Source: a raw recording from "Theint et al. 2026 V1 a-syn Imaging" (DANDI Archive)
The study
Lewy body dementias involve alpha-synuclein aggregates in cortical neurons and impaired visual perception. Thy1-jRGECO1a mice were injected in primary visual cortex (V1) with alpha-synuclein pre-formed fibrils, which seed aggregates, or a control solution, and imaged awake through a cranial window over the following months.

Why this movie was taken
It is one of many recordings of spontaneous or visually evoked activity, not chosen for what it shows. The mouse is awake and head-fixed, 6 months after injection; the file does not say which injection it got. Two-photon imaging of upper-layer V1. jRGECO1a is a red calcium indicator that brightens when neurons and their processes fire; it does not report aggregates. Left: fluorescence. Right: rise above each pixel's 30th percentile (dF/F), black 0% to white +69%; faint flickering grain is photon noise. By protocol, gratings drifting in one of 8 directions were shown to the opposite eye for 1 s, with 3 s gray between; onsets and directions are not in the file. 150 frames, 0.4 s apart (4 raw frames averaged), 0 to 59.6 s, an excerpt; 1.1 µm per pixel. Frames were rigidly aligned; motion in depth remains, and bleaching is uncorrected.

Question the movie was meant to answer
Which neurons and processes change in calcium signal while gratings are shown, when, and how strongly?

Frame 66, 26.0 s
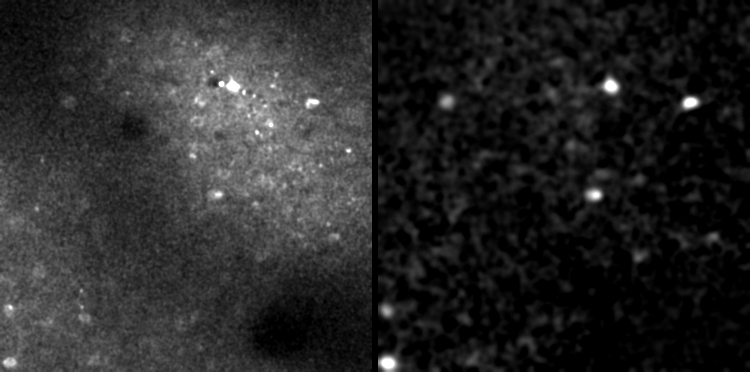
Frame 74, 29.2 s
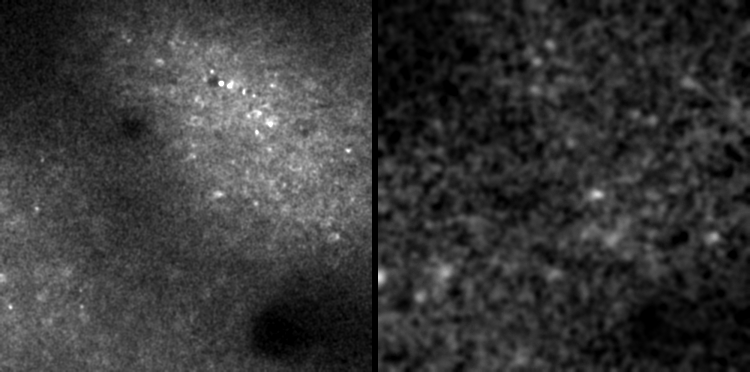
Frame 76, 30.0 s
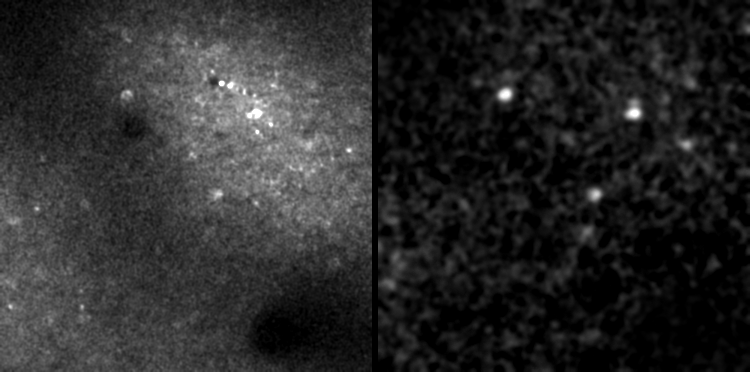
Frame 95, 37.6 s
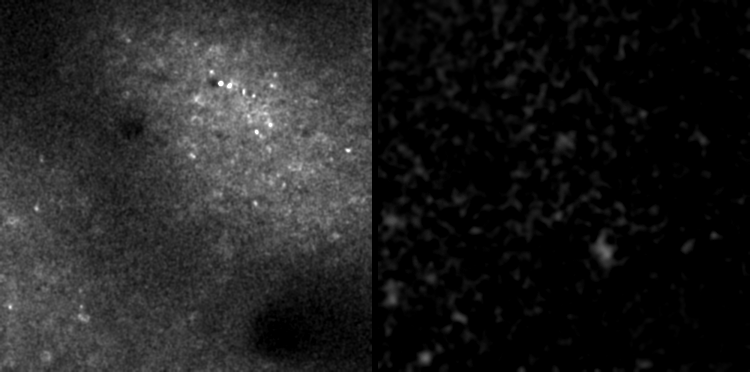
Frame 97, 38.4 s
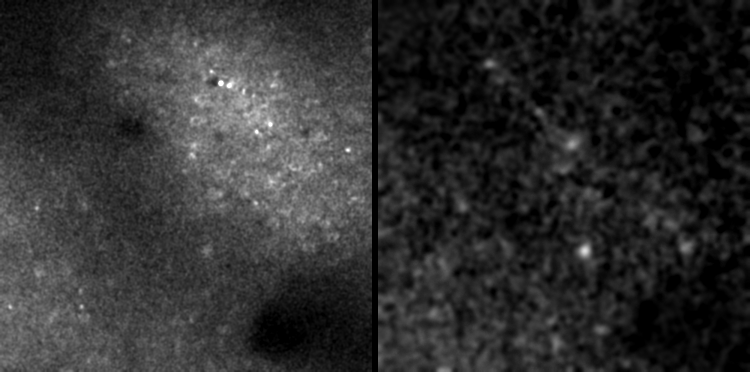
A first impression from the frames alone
Several neuropil lifts fall on one phase of a 4 s grid, but only from about 24 s onward. Seen and noted: broad neuropil rises were recorded at 24.4, 32.4, 40.4, 44.4 and 48.4 s, all spaced by multiples of 4.0 s, the protocol's grating cycle (1 s grating plus 3 s gray). Earlier lifts at 9.2 and 14.4 s, and one at 29.2 s, do not fit that phase, and several expected cycles (28.4, 36.4, 52.4, 56.4 s) show no clear lift. The earlier analysis found only a weak 4.0 s component. Inference: visual drive may reach the neuropil intermittently, gated by grating direction, arousal or adaptation, so a whole-clip average would underestimate it. The noted times were chosen by eye, so the alignment could be partly selection.

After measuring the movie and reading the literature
Stimulus rhythm visible; late neuropil onset unproven
A faint 4-second brightening that probably marks the visual stimulus runs through the whole clip, but the large broad brightness rises follow it weakly at best, and the tests do not show that they begin to follow it only after 24 seconds.

Not testable here: true grating onsets, direction, running and pupil. Against my first reading, a directed test hints at a weak evoked neuropil response, so I do not reject visual drive.

Visual cortex neuropil pools signals from many axons and dendrites. The first reader saw five broad lifts on one phase of the 4 s stimulus cycle, only after 24 s, and proposed intermittent visual drive. All five exist, 4 to 11% above trend, but lifts as large fall off the grid. Automatically found peaks show no preferred phase, overall or after 24 s.

The clip does carry a 4 s rhythm. In the large vessel, after removing shared neuropil signal, brightness rises at the first reader's phase in 15 of 15 cycles, including those called empty. A gain-independent component at 4.0 s is present in 4 of 4 grating movies (three mice) and 0 of 2 spontaneous movies. Identical processing of the spontaneous movies rules out averaging as its source. I infer that it follows the stimulus, and suspect screen light. That cause is unproven: several dim patches match the vessel poorly, some peak a frame earlier, and its size differs across the field. Tissue signal remains a rival.

Does the neuropil itself follow the clock? By two ways of separating it, the omnibus fold is not significant (p 0.21; p 0.34). A contrast aimed at the pulse phase is positive in 10 of 14 cycles (p 0.045), or 11 of 14 (p 0.074), but I chose its window after seeing the data, and allowing any phase gives p 0.21 to 0.30. The fold test works elsewhere: it finds locking in this mouse's other grating movie and in mouse 408, and in neither spontaneous movie. It would miss about half of intermittent 10% responses.

Does it begin at 24 s? Locking is higher later, but the difference is p 0.07 to 0.08, the directed contrast shows no early-late difference (p 0.44) and no window stands out (p 0.77). This mouse's other movie has a mixed late trend but is already locked early; mice 408 and 899 have none. Late-only locking is thus established in 0 of 4 grating movies.

Image match worsens as brightness rises (r -0.62), so arousal-linked activity, movement in depth, or both may shape the lifts. Grating-driven and state-dependent neuropil is already described (PMC5519560); the source paper could not be read. What remains new is an unproven late start. Practically, a gain-independent 4 s component should be checked before averaging neuropil by stimulus.

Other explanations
Weak or intermittent evoked neuropil response through the whole clip (about 35%; as a response starting at about 24 s, about 10%). For: directed contrast positive in 10 of 14 cycles, p 0.045; 7 of 9 late cycles; 4 of 5 named lifts rise with the pulse; this mouse's other grating movie is locked. Against: omnibus fold p 0.21-0.34, any-phase contrast p 0.21-0.30, unbiased peaks spread, early-late p 0.07-0.44. Power: the fold finds 6% on every cycle 77% of the time and 4% only 42%; 10% on half the cycles 45%, so this is not excluded.
Motion in depth as a main cause of lifts (about 25%). For: image match falls as brightness rises (r -0.62), lowest at 22-23.6, 38.8-41.2, 48-48.8 s; unsaturated puncta lose contrast (r -0.36). Against: lateral shift r 0.09 and 0.22; image match has no 4 s component (R2 0.012); haze or noise alone could lower match.
Pulse from tissue (out-of-focus or spatially uneven evoked calcium) rather than light (about 35%). For: the uneven timing and size above. Against: gain-independent part, brevity and near-every-cycle recurrence.
Processing: frame averaging and excerpting were the same for the spontaneous movies, which lack the pulse, so they do not create it. Four-frame averaging makes a 4 s cycle exactly 10 frames, blurs onset to 0.4 s and could hide brief events; the excerpt has only 15 cycles. Saturated pixels 0.05%; no repeated frames.

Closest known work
Nearest, passages opened: PMC5519560. Neuropil in mouse V1 layer 2/3 responds to moving gratings more reliably than cells; stimulus-independent neuropil fluctuations are coherent across at least 200 um and depend on brain state. Same: grating-driven and ongoing broad neuropil signals. Differs: OGB/GCaMP6s, known onsets, moving trials excluded; no late-onset gating in the passages read. Left as new: only an unproven late start.
PMC6181368, passages opened: Thy1-jRGECO1a V1 cells under 8-direction gratings, anesthetized; no neuropil gating in passages read.
PMC4299654, passages opened: two-photon stimulus/analysis toolbox; no screen-light pulse in passages read.
Abstract openings only: PMC8643497, cortical dysfunction with alpha-synuclein; PMC6562203 and PMC5883328, arousal or movement modulates V1.

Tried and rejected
Phase-randomised surrogates are invalid here: a 15-cycle fold depends only on Fourier amplitudes; replaced by rotating each 4 s cycle independently. Frame-on-mean intercepts were noisy because gain and offset trade off; the later gain-map regression may keep some trade-off. The first puncta test used saturating puncta, redone on unsaturated ones. The row/column map for a raster-timed flash was suggestive, not decisive. The vessel-based split removes a vessel-timed pulse from tissue where timing differs; the second split allows spatial gradients and gives the same verdict. Not run because data are lacking: direction, running, pupil, true onsets, rest of the recording. Many tests were made, and p values are not corrected for that.

